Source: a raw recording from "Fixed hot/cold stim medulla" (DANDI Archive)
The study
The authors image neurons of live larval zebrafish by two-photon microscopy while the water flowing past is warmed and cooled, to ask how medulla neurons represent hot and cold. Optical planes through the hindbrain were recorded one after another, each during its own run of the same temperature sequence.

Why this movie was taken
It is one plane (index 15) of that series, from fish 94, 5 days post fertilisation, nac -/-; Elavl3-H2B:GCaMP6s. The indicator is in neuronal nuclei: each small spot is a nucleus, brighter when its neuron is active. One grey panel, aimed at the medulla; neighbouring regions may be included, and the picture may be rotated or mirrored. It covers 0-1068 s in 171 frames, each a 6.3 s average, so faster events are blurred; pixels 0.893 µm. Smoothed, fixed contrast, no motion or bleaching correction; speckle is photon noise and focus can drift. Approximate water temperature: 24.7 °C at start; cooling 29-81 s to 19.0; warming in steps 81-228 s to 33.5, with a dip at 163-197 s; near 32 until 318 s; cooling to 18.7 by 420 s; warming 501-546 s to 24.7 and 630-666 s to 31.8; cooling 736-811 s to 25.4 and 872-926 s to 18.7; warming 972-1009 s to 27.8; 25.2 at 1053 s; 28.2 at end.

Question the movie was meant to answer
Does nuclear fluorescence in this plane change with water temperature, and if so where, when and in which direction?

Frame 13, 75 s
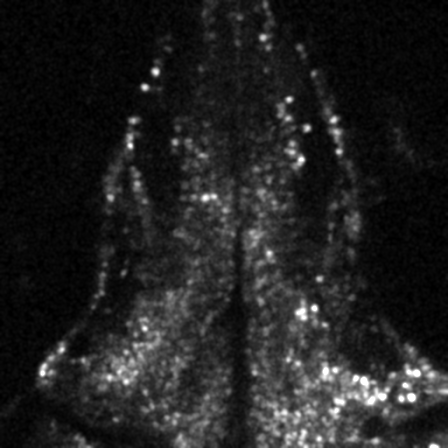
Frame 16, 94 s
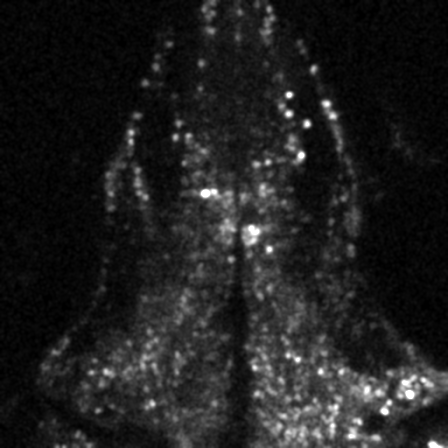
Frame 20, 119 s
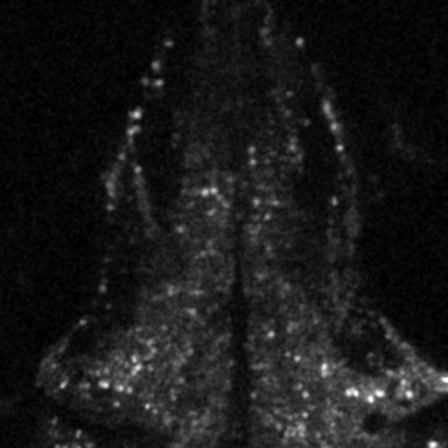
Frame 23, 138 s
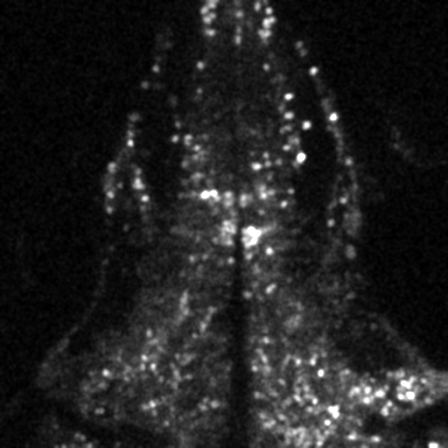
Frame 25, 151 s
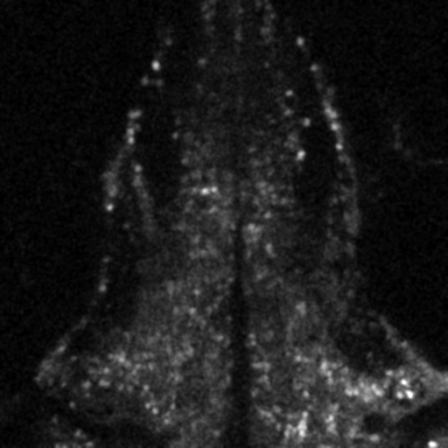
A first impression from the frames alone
One nucleus may report how far temperature has fallen (about 6 °C) rather than cold itself. Seen: this nucleus rises in all four larger coolings and peaks near 82, 358-364, 798-804 and 917 s, while the patch beside it hardly changes. New inference: with roughly linear ramps, each peak comes after a fall of about 5.5-6 °C from the previous held temperature, although the absolute temperature is about 19-20 °C in two cases and about 26 °C in the other two. In the long 32 to 18.7 °C ramp it declines while cooling continues. Its largest response is on the slowest of the four ramps, which argues against simple rate coding. The final 2.6 °C cooling evokes no comparable rise, and the earlier rises began only after roughly 2-4 °C. An adapting cell that compares temperature with a recent baseline would behave this way. Three of the four peaks lie near the ramp end, so only the long ramp really separates the models.

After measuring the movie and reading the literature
A fish brain cell signals cooling, not cold
In one recording of one larval zebrafish, a single hindbrain nucleus lit up late in all four long coolings, at warm and cold temperatures alike, and faded when the temperature held, but nothing shows that it measures a drop of about six degrees.

Two tests that this claim needs are missing. Ramp size and rate were never varied independently, and each ramp was run once in this plane. A third came out mixed: tissue drift, which follows the direction of temperature change, explains this nucleus's trace as well as cooling rate does (R2 0.55 and 0.54).

What is seen is one nucleus that brightens in 4 of 4 large coolings and 0 of 6 warmings, about four- to fourteen-fold, peaking at 82, 364, 798 and 917 s while tissue around it stays flat. Surrounding texture separates firing from focus for two peaks: frames that match those at 364 and 798 s (r 0.88-0.92) include several in which the nucleus is dim. At 917 s the match is moderate, and at 82 s too poor to decide.

It is not a cold detector. Two peaks are near 19 °C and two near 26 °C, and it fades to near baseline in held cold. Absolute level explains 9% of variance; low-passed cooling rate 55%, and leaky or adapting variants 61-67%.

That it reads a drop of about 6 °C is not shown. Half-rise falls are 3.3-5.2 °C, but elapsed times of 32-55 s are nearly as constant. A leaky comparison with a baseline is also a slow filter of rate. The long ramp was to separate them, but its dip and its rebound at 402 s are each only 2-2.5 standard errors, sit on a drift step, and the signal stays above half of peak until cooling ends. The final cooling is too short. No model predicts every left-out ramp, and the adapting one does worst.

Averaging 15 raw frames blurs times by 6 s and 1.3 px smoothing can mix neighbours; neither makes a tenfold change in one spot four times. There is no projection, and clipping only underestimates the 798 s peak.

Cells that follow cooling rate better than cold level exceed a shifted null in 5 of 5 other movies (27-119 per movie), but drift correlates with cooling rate in all six and those cells were not checked for focus. A stricter class like this one exceeds null clearly in 3 of 5, and not in two. Only 7 of 133 strict cells have all half-rise falls between 3 and 6.2 °C.

The nearest paper opened, PMC9946826, shows cooling coded relative to adapted temperature in mouse cortex. What remains is one likely example in zebrafish medulla: a new case of a known kind. Cause, identity and behaviour are untested.

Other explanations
(a) Readout of a fall of about 5-6 °C from the last held temperature: half-rise falls 4.4, 5.2, 4.5, 3.3 °C, but elapsed times (40, 40, 55, 32 s) are nearly as constant because rates differ only 1.6-fold. About 10%. (b) Delayed, adapting response timed from cooling onset: not separable here; inside the family of the best explanation. (c) Plain rate coding without build-up or adaptation: does not predict the largest response on the slowest ramp; about 7%. (d) Absolute cold level: rejected (R2 0.09; 2 of 4 peaks near 26 °C). (e) Focus shift: drift fits as well as rate (0.55 against 0.54); rejected as the main cause for the 364 and 798 s peaks, unlikely at 917 s, weakly tested at 82 s. About 8%; it may also shape amplitudes and the 377-402 s dip. (f) Movement- or state-related firing during cooling: no behaviour supplied; about 7%. (g) Thermal brightening of the indicator: annulus flat and cell dim in cold holds; rejected.

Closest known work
PMC9946826 (opened), the nearest: in mouse insular cortex, cooling responses follow the size of the temperature change across adapted temperatures of 32, 26 and 22 °C, while warming follows absolute temperature; it says this agrees with primary afferents and spinal neurons (citing Ran et al. 2016 among others, which I did not open). Same: cooling coded relative to adapted temperature. Differs: mouse, cortex, 2 s steps, repeats, populations. PMC10624821 (opened): fly second-order neurons with adapting responses to rate of change; differs in responding to heating too and to fast changes. PMC5868122 (opened): not relevant. Left as new: one example in zebrafish medulla on slow ramps, one trial per ramp; no new coding rule.

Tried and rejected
Absolute-level model (R2 0.09). Focus shift as sole cause (weak for the 82 s peak). Suppression when the plane-wide population turns on: frame-to-frame r -0.09. Mirror-side partner: none of the most correlated nuclei is at the mirrored site. Local group: 32 nuclei within 45 px, best r 0.59. A common 6 °C rule: 7 of 133 strict cells. Leave-one-ramp-out fits, including adapting models: all fail on the long ramp. Temperatures are interpolated from approximate breakpoints, so differences of 0.5 °C mean little. The cell was picked by eye because it stood out, so its 'largest on the slowest ramp' pattern is a selected one.

